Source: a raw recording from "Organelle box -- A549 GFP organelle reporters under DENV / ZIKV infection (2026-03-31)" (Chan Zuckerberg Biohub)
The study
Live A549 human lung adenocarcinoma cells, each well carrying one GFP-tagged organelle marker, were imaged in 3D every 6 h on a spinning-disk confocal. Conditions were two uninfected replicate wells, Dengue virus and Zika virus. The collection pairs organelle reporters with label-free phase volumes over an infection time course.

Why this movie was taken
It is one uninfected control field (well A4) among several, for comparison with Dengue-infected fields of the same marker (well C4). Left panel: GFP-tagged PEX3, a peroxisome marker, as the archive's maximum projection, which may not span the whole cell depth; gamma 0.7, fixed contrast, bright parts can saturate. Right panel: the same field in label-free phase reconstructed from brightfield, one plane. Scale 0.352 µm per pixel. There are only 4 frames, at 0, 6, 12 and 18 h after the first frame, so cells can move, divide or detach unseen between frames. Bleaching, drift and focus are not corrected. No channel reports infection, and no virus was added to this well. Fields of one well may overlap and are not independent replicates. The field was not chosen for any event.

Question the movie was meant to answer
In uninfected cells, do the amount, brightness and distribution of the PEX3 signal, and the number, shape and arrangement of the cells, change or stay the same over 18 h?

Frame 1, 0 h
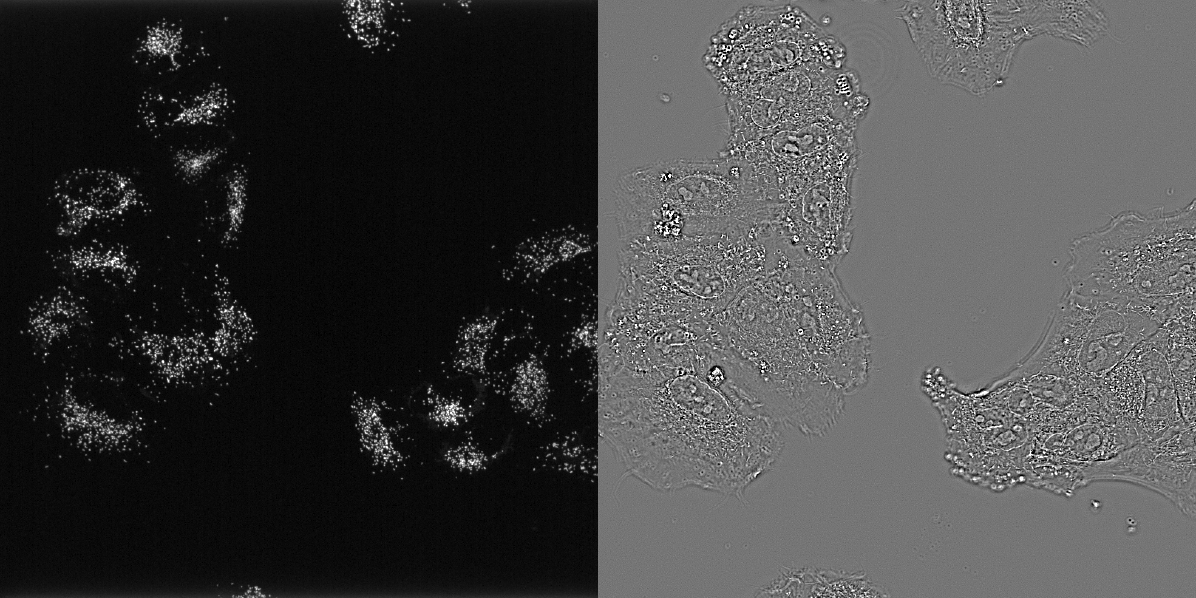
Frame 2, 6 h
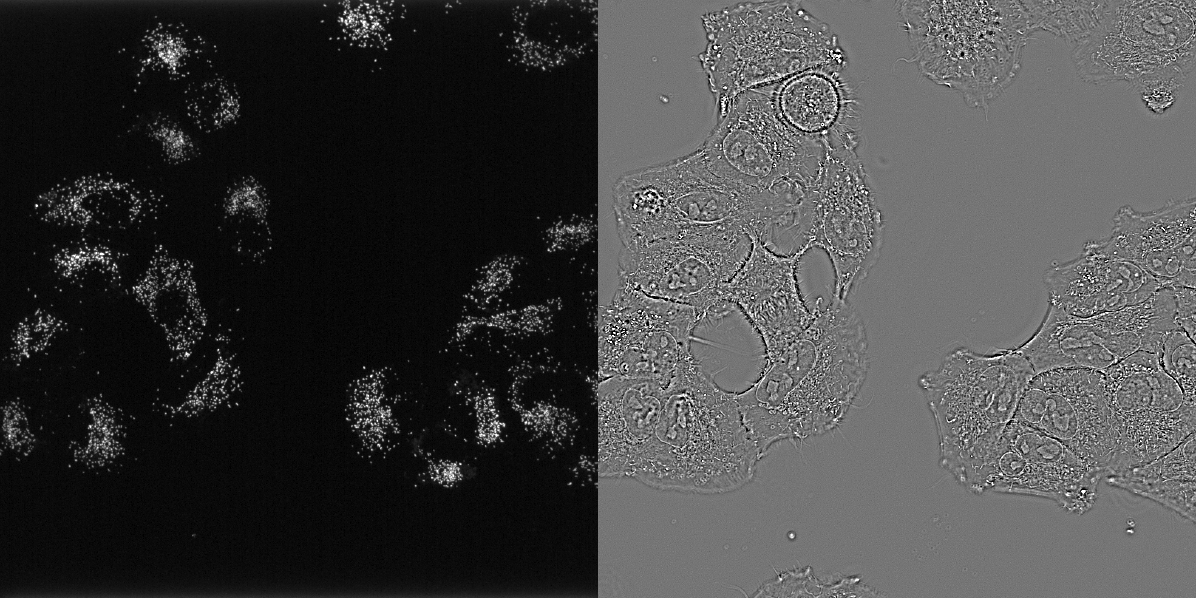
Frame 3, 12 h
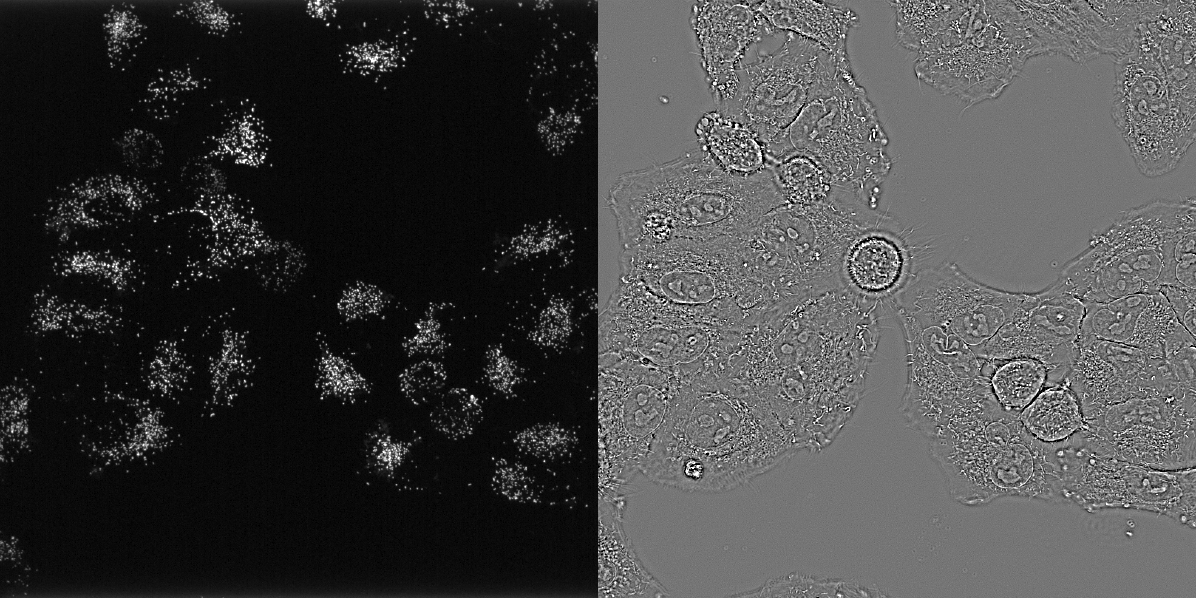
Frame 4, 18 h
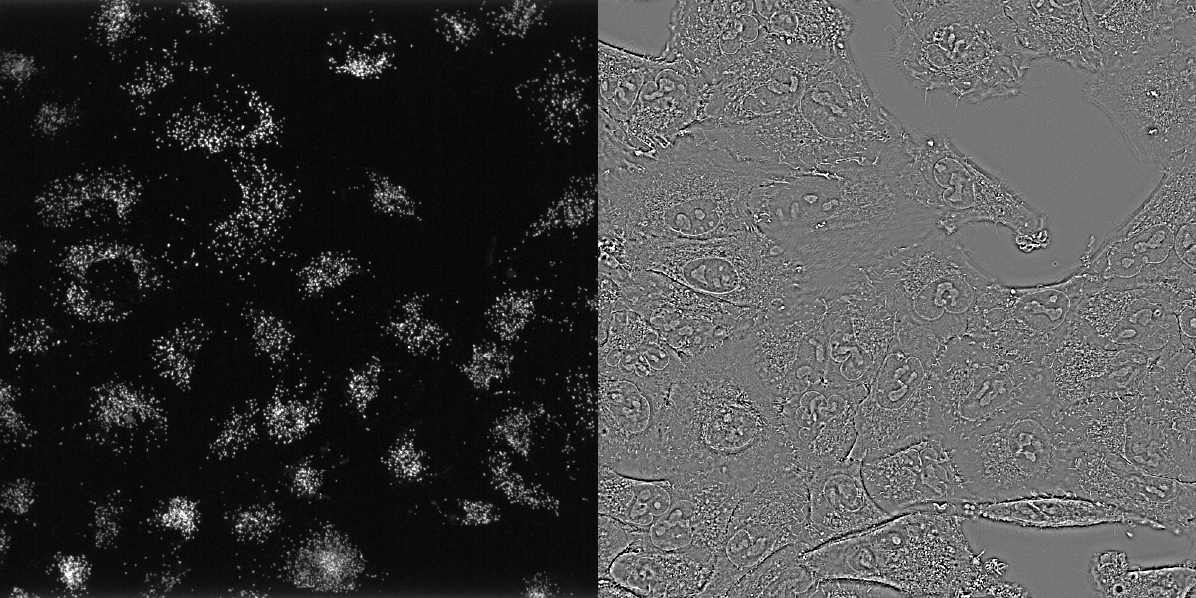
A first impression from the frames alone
PEX3 dimming seems graded with the degree of rounding, and bright flat cells later occupy the same places. Frames: the 6 h round cell has discrete puncta about 40% dimmer than the flat cell there at 0 h, and two flat cells with bright puncta lie there at 12 h. At 12 h the smooth, fully round cell looks dim and hazy, while the side-by-side pair in the right island keeps sharper, brighter puncta in rings around dark centres. Inference: the tallest cells lose most signal, as expected if part of the cell lies outside the projected depth, and signal returns on flattening. Alternatives are dispersal of puncta or a mitotic change in PEX3. Uninfected rounding could therefore imitate infection-related peroxisome loss when fields are compared on intensity alone.

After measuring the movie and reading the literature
Dividing cells often show dimmer peroxisome dots
In 14 of 17 rounded or partly rounded human lung cells, the peroxisome dots were dimmer than those of flat cells in the same picture (typically by about 30%), but the dimming did not track how round the cell looked and its cause cannot be settled from flattened images.

The test that would settle this, full-depth PEX3 against cell height, cannot be run on projections; the substitute test for grading came out against it.

When cultured cells divide they round up. The first reader saw dim peroxisomes in rounded cells of this uninfected field, proposed that dimming grows with rounding because tall cells leave the imaged depth, and warned that this could mimic virus-induced peroxisome loss.

The rounded cells look like cells in division: bristly spheres, a necked pair, a side-by-side pair, though there is no DNA marker. In 14 of 17 rounded or partly rounded cells, peroxisome dots are dimmer than flat-cell dots of the same frame. The median for the first 16 is 0.72 and does not depend on outline size or spot threshold. The effect is weaker outside the main movie (0.76, 8 of 10), and one movie of five does not repeat it. Bleaching and saturation are not the cause.

The grading fails. Dot brightness shows no relation to halo depth or radius; the dimmest cell is one of the necked pair, and a strongly haloed cell of the right-island pair is at 0.89. These are proxies on few cells, so a moderate relation could be missed.

The projection could have produced the dimming. A maximum projection over limited depth drops dots and can show others out of focus, and shrinking to display size adds smoothing. Random loss of dots alone is not enough: it would leave the rest as bright (0.97 in simulation), whereas the dots are dimmer. But defocus near the slab edge was not modelled, spots are only slightly broadened, and dot counts do fall in the five main-movie cells at 12 h (0.38 to 0.79), four of them daughters. In 6 of 7 single round cells the count is kept. Optical loss is the simplest reading, yet untested; a true fall in PEX3-GFP per peroxisome cannot be excluded.

Part of the main-movie story may be dimness that was there before. Two hazy flat clouds, at or near the sites of the later necked pair and smooth round cell, were among the dimmest at 0 and 6 h, and the bright cells there at 18 h may be neighbours. Only the 6 h cell gives a plausible bright, dim, bright sequence, with identity resting on position.

No paper accompanies the record. RoundMi already describes uneven fluorescence and projection artefacts in rounded cells, for mitochondria; what is left is one more marker and a size for it. That rounding can lower PEX3 intensity without infection is seen in two uninfected wells, so excluding rounded cells before comparing fields is reasonable. Whether it changes an infection result was not tested.

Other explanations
Pure truncation graded with height: about 10% as sole cause. For: the archive says the projection may not span the cell; sums fall; counts fall in all five main-movie 12 h cells. Against: dots themselves are dimmer, and there is no relation with halo or radius. The simulation removed dots at random and did not model defocused dots at the slab edge, so truncation with defocus is not excluded and belongs to the best explanation.
Real fall in PEX3-GFP per peroxisome at division (smaller dots, dilution, reduced supply): about 12%. For: dots dimmer with little broadening; count kept in 6 of 7 single round cells. Against: 3 of 17 at or above flat brightness; no full-depth sum or second marker.
Cell-to-cell expression only: about 20% as sole cause. For: dim flat precursors at two main sites; ratios from 0.38 to 1.39. Against: 14 of 17 below flat cells of the same frame; the dimming persists outside the main movie, though weaker (0.76).
Motion blur: a few percent; not enough broadening.
Halved content in daughters: may lower counts and sums of pairs, but single round cells also have sum 0.61x (pairs 0.58x).
Bleaching, saturation: excluded as causes.
Dying cells: not favoured, from paired and bridged shapes; no death or DNA marker.

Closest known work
Nearest: PMC13398926 (opened), RoundMi. It says rounded mitotic cells are hard to quantify, that mitochondria there show variable fluorescence because of their spread along Z, and that projections cause artefacts. Same: the general measurement problem. Differs: mitochondria, morphology rather than intensity. Left as new: only the count and size of the PEX3 effect in A549 (14 of 17, about 30%).
PMC2633614 (opened): mRuby-PTS peroxisomes through mitosis in HEK293, HeLa and NIH3T3, clustering at spindle poles. Same: peroxisomes as dots in dividing cells. Differs: passages read concern position and inheritance, not brightness; matrix marker.
PMC8874546 (opened): Zika capsid lowers peroxisome abundance in A549, and reduced numbers in Dengue- and Zika-infected cells are cited. Same: the readout rounding could confuse. Differs: passages read do not address mitotic cells.
PMC4172262 (opened): PEX3 imported into existing peroxisomes via the ER (abstract); no mitotic brightness passage found.
Searches were limited to open papers, titles and abstracts.

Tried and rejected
Grading with halo depth or radius: no relation. Smaller outlines, higher threshold: result stable, weaker without the main movie. Local flat comparison: 12 of 14 testable cells dimmer; its printed p value is not used because two cells had no local comparison. Crowding: isolated spots still 0.69. Blur: little broadening; synthetic blur would have been detected. Random-loss simulation: matches the sum, not dot height. Radial dot density: variable, confounded by chromosomes, not decisive. Before/after sums: limited by merged clouds and uncertain identity. A fifth other movie: one rounded cell, not dimmer. No infected-versus-control comparison was made. Outlines were hand-drawn, without blinding.

